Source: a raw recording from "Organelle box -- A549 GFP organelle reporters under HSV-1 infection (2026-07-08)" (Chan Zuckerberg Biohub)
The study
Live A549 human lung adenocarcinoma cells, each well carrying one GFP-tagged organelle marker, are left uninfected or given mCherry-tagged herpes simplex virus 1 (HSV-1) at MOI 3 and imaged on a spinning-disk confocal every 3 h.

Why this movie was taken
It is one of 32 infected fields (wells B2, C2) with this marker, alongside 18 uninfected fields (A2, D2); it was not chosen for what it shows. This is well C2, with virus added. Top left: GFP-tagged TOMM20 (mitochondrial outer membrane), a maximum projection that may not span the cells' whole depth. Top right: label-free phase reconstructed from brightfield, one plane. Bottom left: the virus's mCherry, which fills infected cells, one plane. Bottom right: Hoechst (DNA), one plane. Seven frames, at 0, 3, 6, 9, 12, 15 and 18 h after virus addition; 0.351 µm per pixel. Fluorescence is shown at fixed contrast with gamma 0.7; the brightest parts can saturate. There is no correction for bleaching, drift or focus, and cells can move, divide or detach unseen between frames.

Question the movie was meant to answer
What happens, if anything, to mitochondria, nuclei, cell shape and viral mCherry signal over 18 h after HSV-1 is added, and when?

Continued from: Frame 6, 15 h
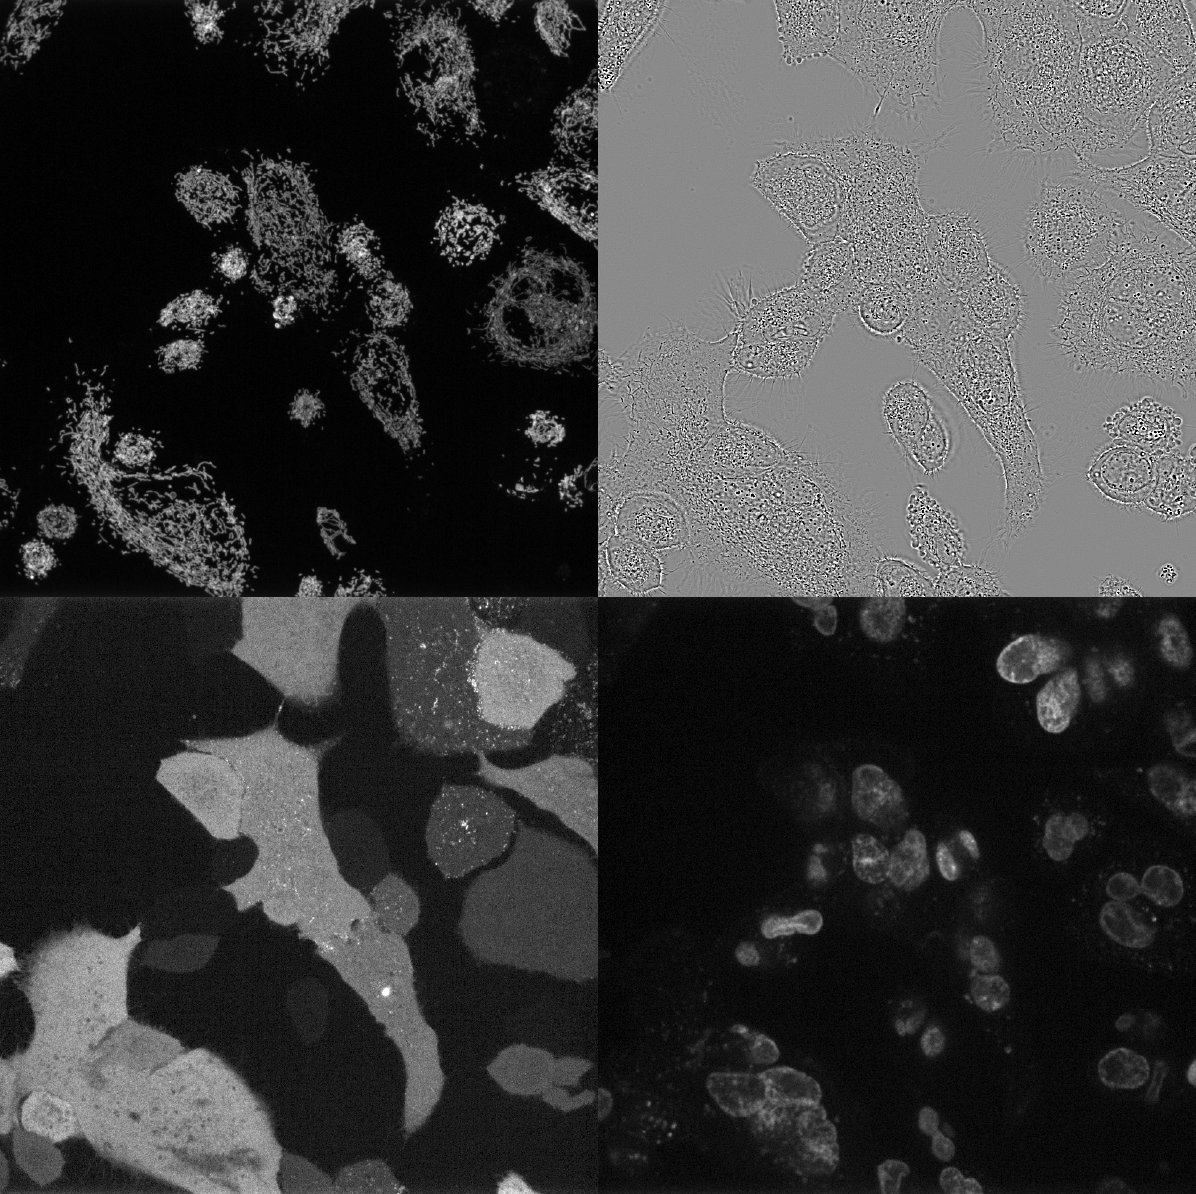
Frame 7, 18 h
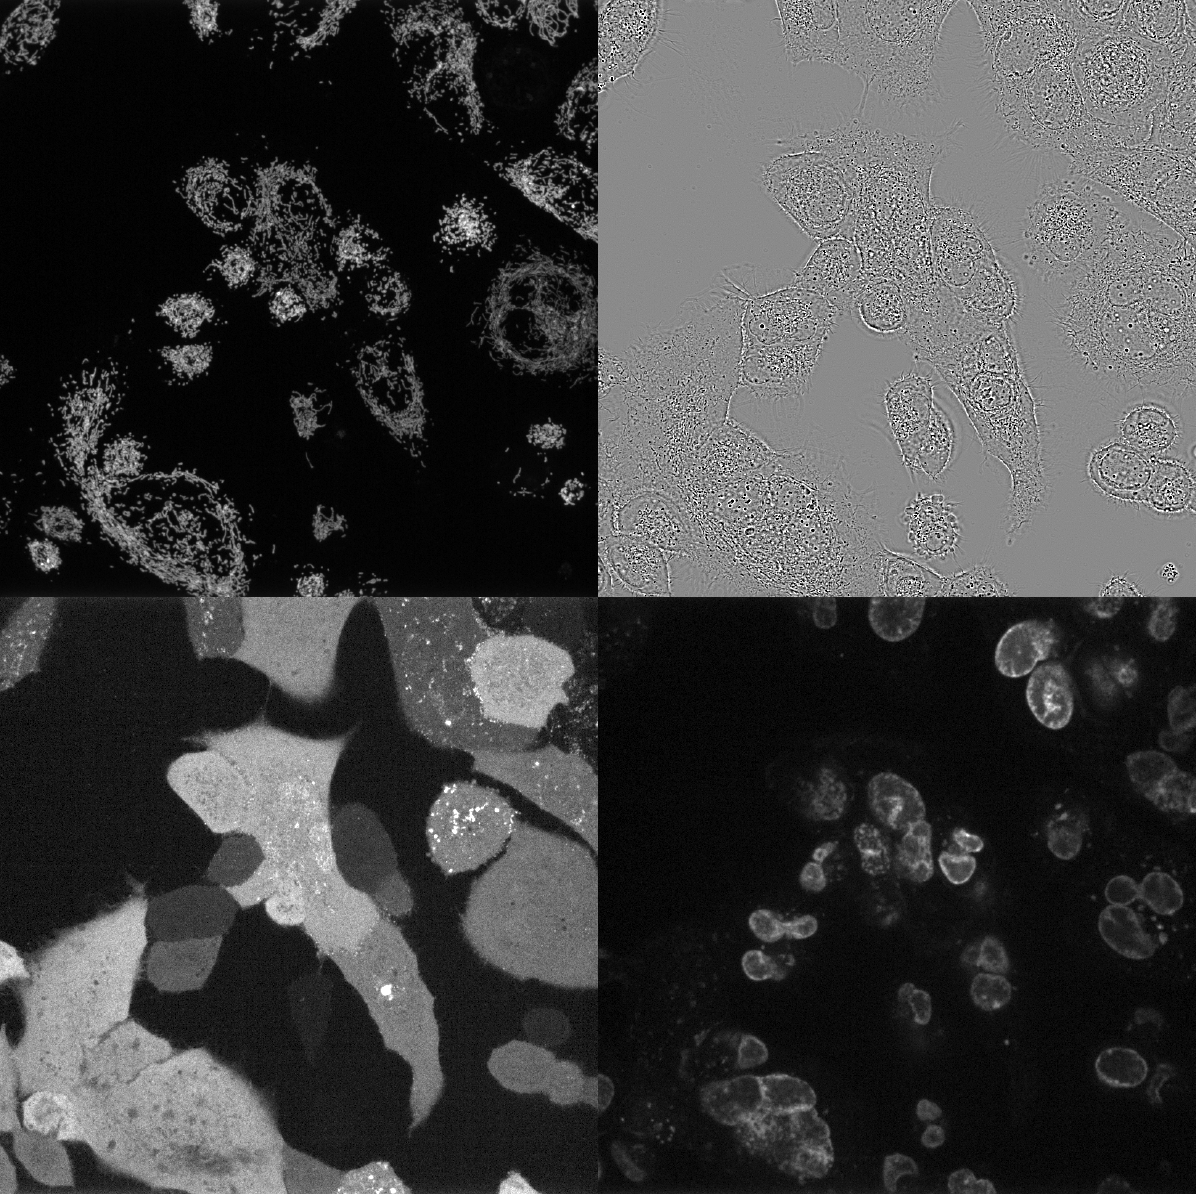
By 18 h productive infection involves nearly the whole sheet, with few cells obviously lost. Late starters bordering the central cells, faint at 15 h, have brightened severalfold, as has the giant cell, while sharp intensity steps between touching cells still argue against free mixing across those borders. These late starts could be slow first infections or spread from neighbours.

The giant cell's rounded neighbour has gained large, bright puncta as its already fragmented mitochondria drew into a tighter cluster; viral assembly or vesicle build-up are both possible. In the earliest, multinucleate region, mitochondria form shorter, sparser pieces over the packed nuclei and a dense band along one flank. In one central cell the pieces are still short but now circle a cleared nucleus, so organelles are being repositioned, with no clear sign of threads re-forming. Across the field connected mitochondrial pieces are at their shortest, about 11 µm against 19 µm at 9 h.

More nuclei have Hoechst-rimmed, darker interiors, and the central nuclei have also drawn together. DNA staining within nuclei is about twice as uneven as at the start, with no such change in uninfected cells, as expected from chromatin margination. One small cell that has blebbed since 12 h is now rounder with mCherry near background, while a lower-right cell that blebbed at 15 h is smooth again, keeping shape change an unreliable infection marker.

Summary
HSV-1 delivers its genome to the nucleus, and the infected A549 cells then make viral proteins, including the mCherry reporter. From 0 to 3 h no reporter showed and a probable mitosis finished, but mitochondria were already lengthening. At 6 h two cells carried faint mCherry. At 9 h several cells were clearly positive, the first had probably fused with a negative neighbour, and a first nucleus showed chromatin pressed into a rim and bar, consistent with viral replication compartments. By 12 h central cells had filled with mCherry and rimmed nuclei were commoner. By 15 to 18 h nearly all the sheet was positive, although many touching cells kept very different levels. Mitochondria were longest at 6 to 9 h, then became shorter, granular or clustered around nuclei from 12 h, unevenly. Cells retracted and gaps widened; some rounded or blebbed, at times reversibly, but few were obviously lost. Cell-to-cell differences in genome dose or activation probably explain the asynchrony; onset differing by over 3 h is known from other HSV-1 work (PMC5671993), and spread from neighbours could contribute later.

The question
Largely. mCherry is absent at 0 to 3 h, present in two cells at 6 h, definite at 9 h and nearly sheet-wide by 18 h. Hoechst-rimmed, darker interiors appear at 9 h and spread through 18 h, though one optical plane misses some nuclei; two uninfected fields show no rise in nuclear unevenness. Connected mitochondrial pieces average 14 µm at 0 h, 17 to 19 µm at 3 to 9 h and 11 µm at 18 h. Two other infected fields show the same rise and fall, three uninfected fields neither, so both phases are probably infection effects, although the infected sheets are also sparser. Early elongation agrees with other work, where fragmentation comes late (PMC11045090). Free space grows from about 15% at 3 h to 30%, while uninfected sheets divide and close, so retraction fits infection at the population level; in single cells, shape is a poor marker, because blebbing also occurs at background mCherry. Hoechst dims similarly without virus, so its dimming is not an infection effect; TOMM20-GFP dims only somewhat more than in controls.

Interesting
1. Mitochondria lengthened before most cells showed any mCherry, then shortened as reporter accumulated. Early viral proteins or stress signalling may first favour fusion and later fission, or cell shape may drive both. The two phases are fairly certain, the cause is not. Test: track single cells from virus addition, with inactivated virus and with DRP1 inhibition.

2. A cell negative at 6 h shared its positive neighbour's exact mCherry level and mitochondrial network by 9 h, and the nuclei then drew together. Fusion is the likeliest reading, fairly sure but not proven; the nuclei could then gather along microtubules. Test: membrane label, mixing of two differently labelled cell populations, nocodazole.

3. Bright mCherry puncta enlarged in the giant cell's neighbour by 18 h, yet stayed sparse in some cells with brighter diffuse signal. They could be viral assembly sites, endosomes taking up neighbours' particles, or reporter aggregates. The puncta are certain, their identity unknown. Test: capsid, glycoprotein and lysosome co-staining; blocking viral DNA replication.

